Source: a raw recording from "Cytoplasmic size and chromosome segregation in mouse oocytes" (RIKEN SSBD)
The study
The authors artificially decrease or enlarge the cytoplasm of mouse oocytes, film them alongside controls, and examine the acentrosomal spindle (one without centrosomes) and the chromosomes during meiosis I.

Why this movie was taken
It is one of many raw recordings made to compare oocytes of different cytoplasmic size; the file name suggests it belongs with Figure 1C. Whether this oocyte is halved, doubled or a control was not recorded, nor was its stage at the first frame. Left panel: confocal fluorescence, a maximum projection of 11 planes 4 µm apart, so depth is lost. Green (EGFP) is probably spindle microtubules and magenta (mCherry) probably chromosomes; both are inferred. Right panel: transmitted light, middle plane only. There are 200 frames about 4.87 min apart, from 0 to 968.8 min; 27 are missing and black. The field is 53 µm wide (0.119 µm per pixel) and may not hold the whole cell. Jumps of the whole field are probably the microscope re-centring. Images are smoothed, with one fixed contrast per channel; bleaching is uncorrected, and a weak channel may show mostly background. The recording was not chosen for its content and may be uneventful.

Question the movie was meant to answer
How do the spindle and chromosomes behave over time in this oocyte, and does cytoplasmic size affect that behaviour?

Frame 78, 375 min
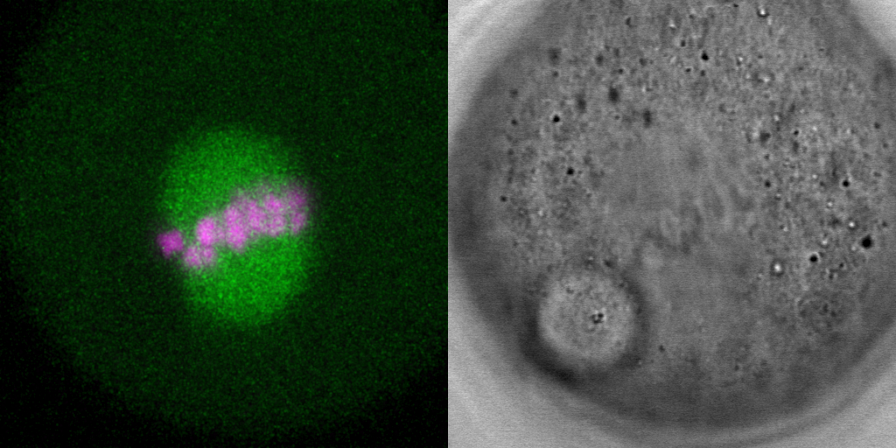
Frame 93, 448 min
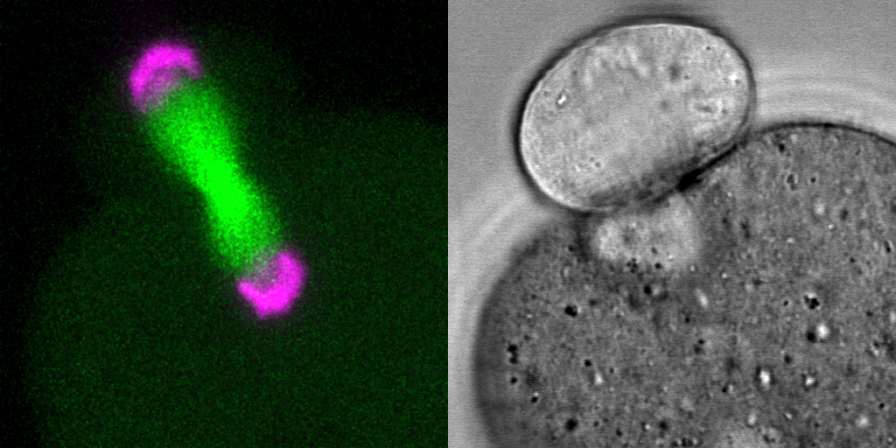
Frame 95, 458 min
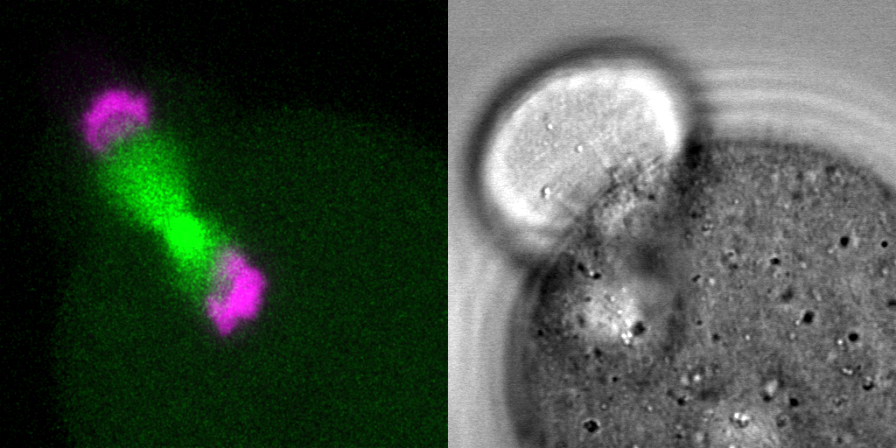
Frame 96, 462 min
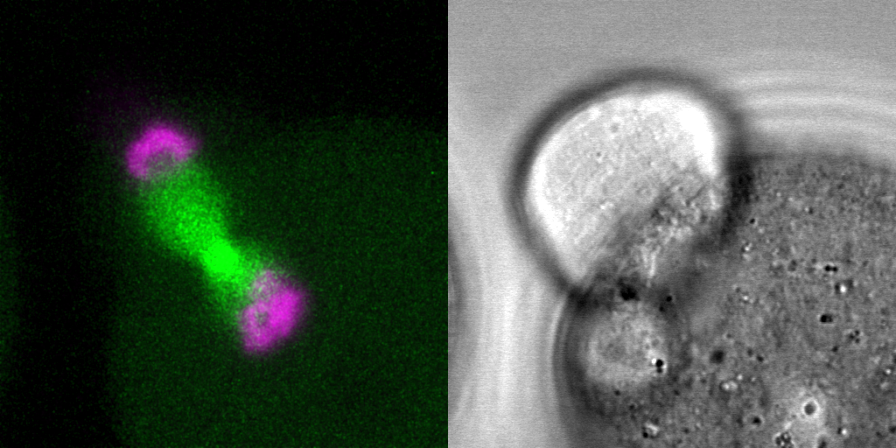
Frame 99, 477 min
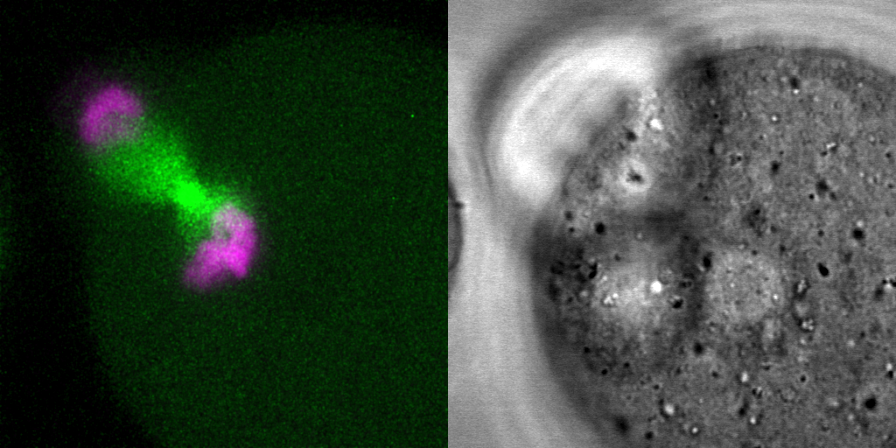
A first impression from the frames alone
The meiosis II spindle narrows proportionally more than it shortens, and its cross-section falls by about half, as chromosome content does. Frames: from 355 to 414 min the meiosis I barrel and its plate are about 17 µm wide and the spindle about 24 µm long. In the side views at 716-774 min the meiosis II barrel is about 11-12 µm wide and 19-21 µm long, and the end-on rosette is also 12-13 µm across. Width thus falls by about 30% and length by under 20%, giving a cross-section ratio near one half. Known: anaphase I halves the chromosome content (20 bivalents become 20 dyads). Inference: the polar body (about 28 by 20 µm) removes only about 6% of the volume of a 57 µm cell, so cytoplasmic volume alone is a poor explanation. Chromatin amount or kinetochore number may set spindle girth, with length controlled partly separately. The notes considered length only. Tilt affects length more than width, which makes width the safer measure here.

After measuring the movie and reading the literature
Second meiotic spindle is slimmer, as already reported
In all three mouse egg cells that could be measured through both divisions, the second spindle was about 17-37% narrower and 3-25% shorter than the first, a slimming already reported in print and attributed there to the halved chromosome material.

The tests that would prove the cause, altering chromosome number at fixed cell volume or the reverse, are absent from these movies. What can be tested is the shape change, and it is real but already in print.

When a mouse oocyte goes from its first to its second meiotic division it loses half its chromosome material and little cytoplasm. In 3 of 3 oocytes where both divisions can be seen side-on, the second spindle is narrower, and it narrows proportionally more than it shortens. In the main movie late meiosis I measures 22.8 by 15.6 µm and meiosis II 19.4 by 9.8 µm. Width ratios are 0.63-0.70 in the main movie, 0.79-0.83 in L13 and 0.71-0.72 in L2; length ratios are 0.75-0.85, 0.91-0.96 and 0.90-0.97. L31 could not be tested because its meiosis II spindle was never cleanly side-on and in view.

Several results narrow the claim. Cross-section ratios span 0.39-0.69, so 'about half' is not constant. Against the earlier main meiosis I window the contrast is slight (0.70 against 0.75), and at a low cut-off in L13 it nearly vanishes (0.86 against 0.88). The main meiosis I spindle itself widens from 10.7 to 15.8 µm at constant chromosome content. Meiosis II widths rank with cell size in 3 of 3 oocytes, although meiosis I widths do not.

Could the projection have made it? Narrowing itself is unlikely to be an artefact: cut-off sweeps, direct cross-profiles and end-on views agree. Length is more exposed to tilt, and the side views were selected, so the exact contrast between length and width is less secure.

The mechanism is untested here. The nearest paper opened, PMC13661270, reports mouse metaphase I plates 33% wider than metaphase II plates with length differing by at most 7%, attributes this to chromosome crowding, and supports it with ploidy changes and compression. I take this as the likeliest main cause (about 60%). Stage-specific cytoplasm is the chief rival (about 25%): TPX2 and Prc1 rise between divisions, and nucleus exchange shows cytoplasm setting spindle size. Volume loss is less likely but not excluded. Kinetochore number is weak, because each half-spindle has 20 functional attachment units in both divisions (established knowledge).

Two of three oocytes narrow more than the published scaling predicts and one does not; with three oocytes this is a lead only. The source abstract and record do not mention the comparison, and its full text was unavailable. What is left as new is a same-cell live confirmation in three oocytes of unrecorded treatment. Interest is low.

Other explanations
1. Stage-specific cytoplasm acting with chromatin, about 25% as the main cause. For: TPX2 rises from MI to MII and expressing it without its N-terminus gives MI-length MII spindles (36±5 vs 23±2 µm); Prc1 is upregulated in MII; mouse-pig nucleus exchange makes spindle size follow cytoplasm; MI girth changes at constant chromatin. Against: size data in those papers are mainly length. Untested here.
2. Loss of volume, about 8%. For: main fitted diameter falls from 60.4 to 56.6 µm, a nominal 18% of volume against about 5-6% in the polar body (first reader's size), so part is probably fit error; MII widths rank with cell size in 3 of 3 oocytes. Against: MI widths do not (main 15.6 at 60 µm, L2 15.4 at 70, L31 14.3 at 58, L13 12.5-13.1 at 58). Diameters are poor for L2 MII (no fit passed the strict filter) and L13 (few).
3. Tilt, threshold or brightness artefact, under 3% for narrowing itself; tilt could still bias length and hence the length-width contrast.
4. Kinetochore number, weak: functional attachment units per half-spindle are 20 in both divisions (established knowledge).
5. Flattening of the MII spindle by the cortex, about 4%: depth is lost, but end-on main spindles are near round (elongation 1.13-1.15).

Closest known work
PMC13661270 (opened, passages around search words), nearest: mouse MI plates 33% wider than MII plates, human 23%, spindle length differing by no more than 7%; explained by twice the ploidy and chromosome crowding; width and length independently controlled; tetraploid pig plates 26% wider. Same: organism, observation and proposed cause. Differs: measured from published images by plate width; here the same three living oocytes are followed through both divisions and spindle width is measured too.
PMC7253481 (opened, passages): bipolar criterion aspect ratio above 1.2 in MI but 1.6 in MII, implying slimmer MII spindles.
PMC2556383 (opened, passages): MII spindle 23±2 µm against classical MI 36±5 µm; TPX2; length.
PMC4728387 (opened, passages): cytoplasm, not nucleus, sets meiotic spindle size across mouse and pig.
PMC12311101 (opened, passages): MI and MII spindle proteins; no width comparison in the passages read.
PMC12800424 (opened, passages): DNA-to-cytoplasm ratio in embryos; no MI/MII comparison seen.
Left as new: only a same-cell live confirmation in three oocytes.

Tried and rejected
Exact halving of cross-section as a constant: rejected (0.39-0.69). Narrowing as a tilt or threshold artefact: rejected. My earlier statement that width within a stage does not follow cell size: withdrawn for MII, where 3 of 3 rank with it; kept for MI. Chromosome volume from red intensity: not attempted, since gamma, clipping and per-movie contrast make it unreliable. Polar-body spindle in L31 as a same-chromatin, small-cytoplasm test: no clear spindle edge and scattered chromosomes. Diameters of L13 late MI and L2 MII: no fit passed the strict filter.

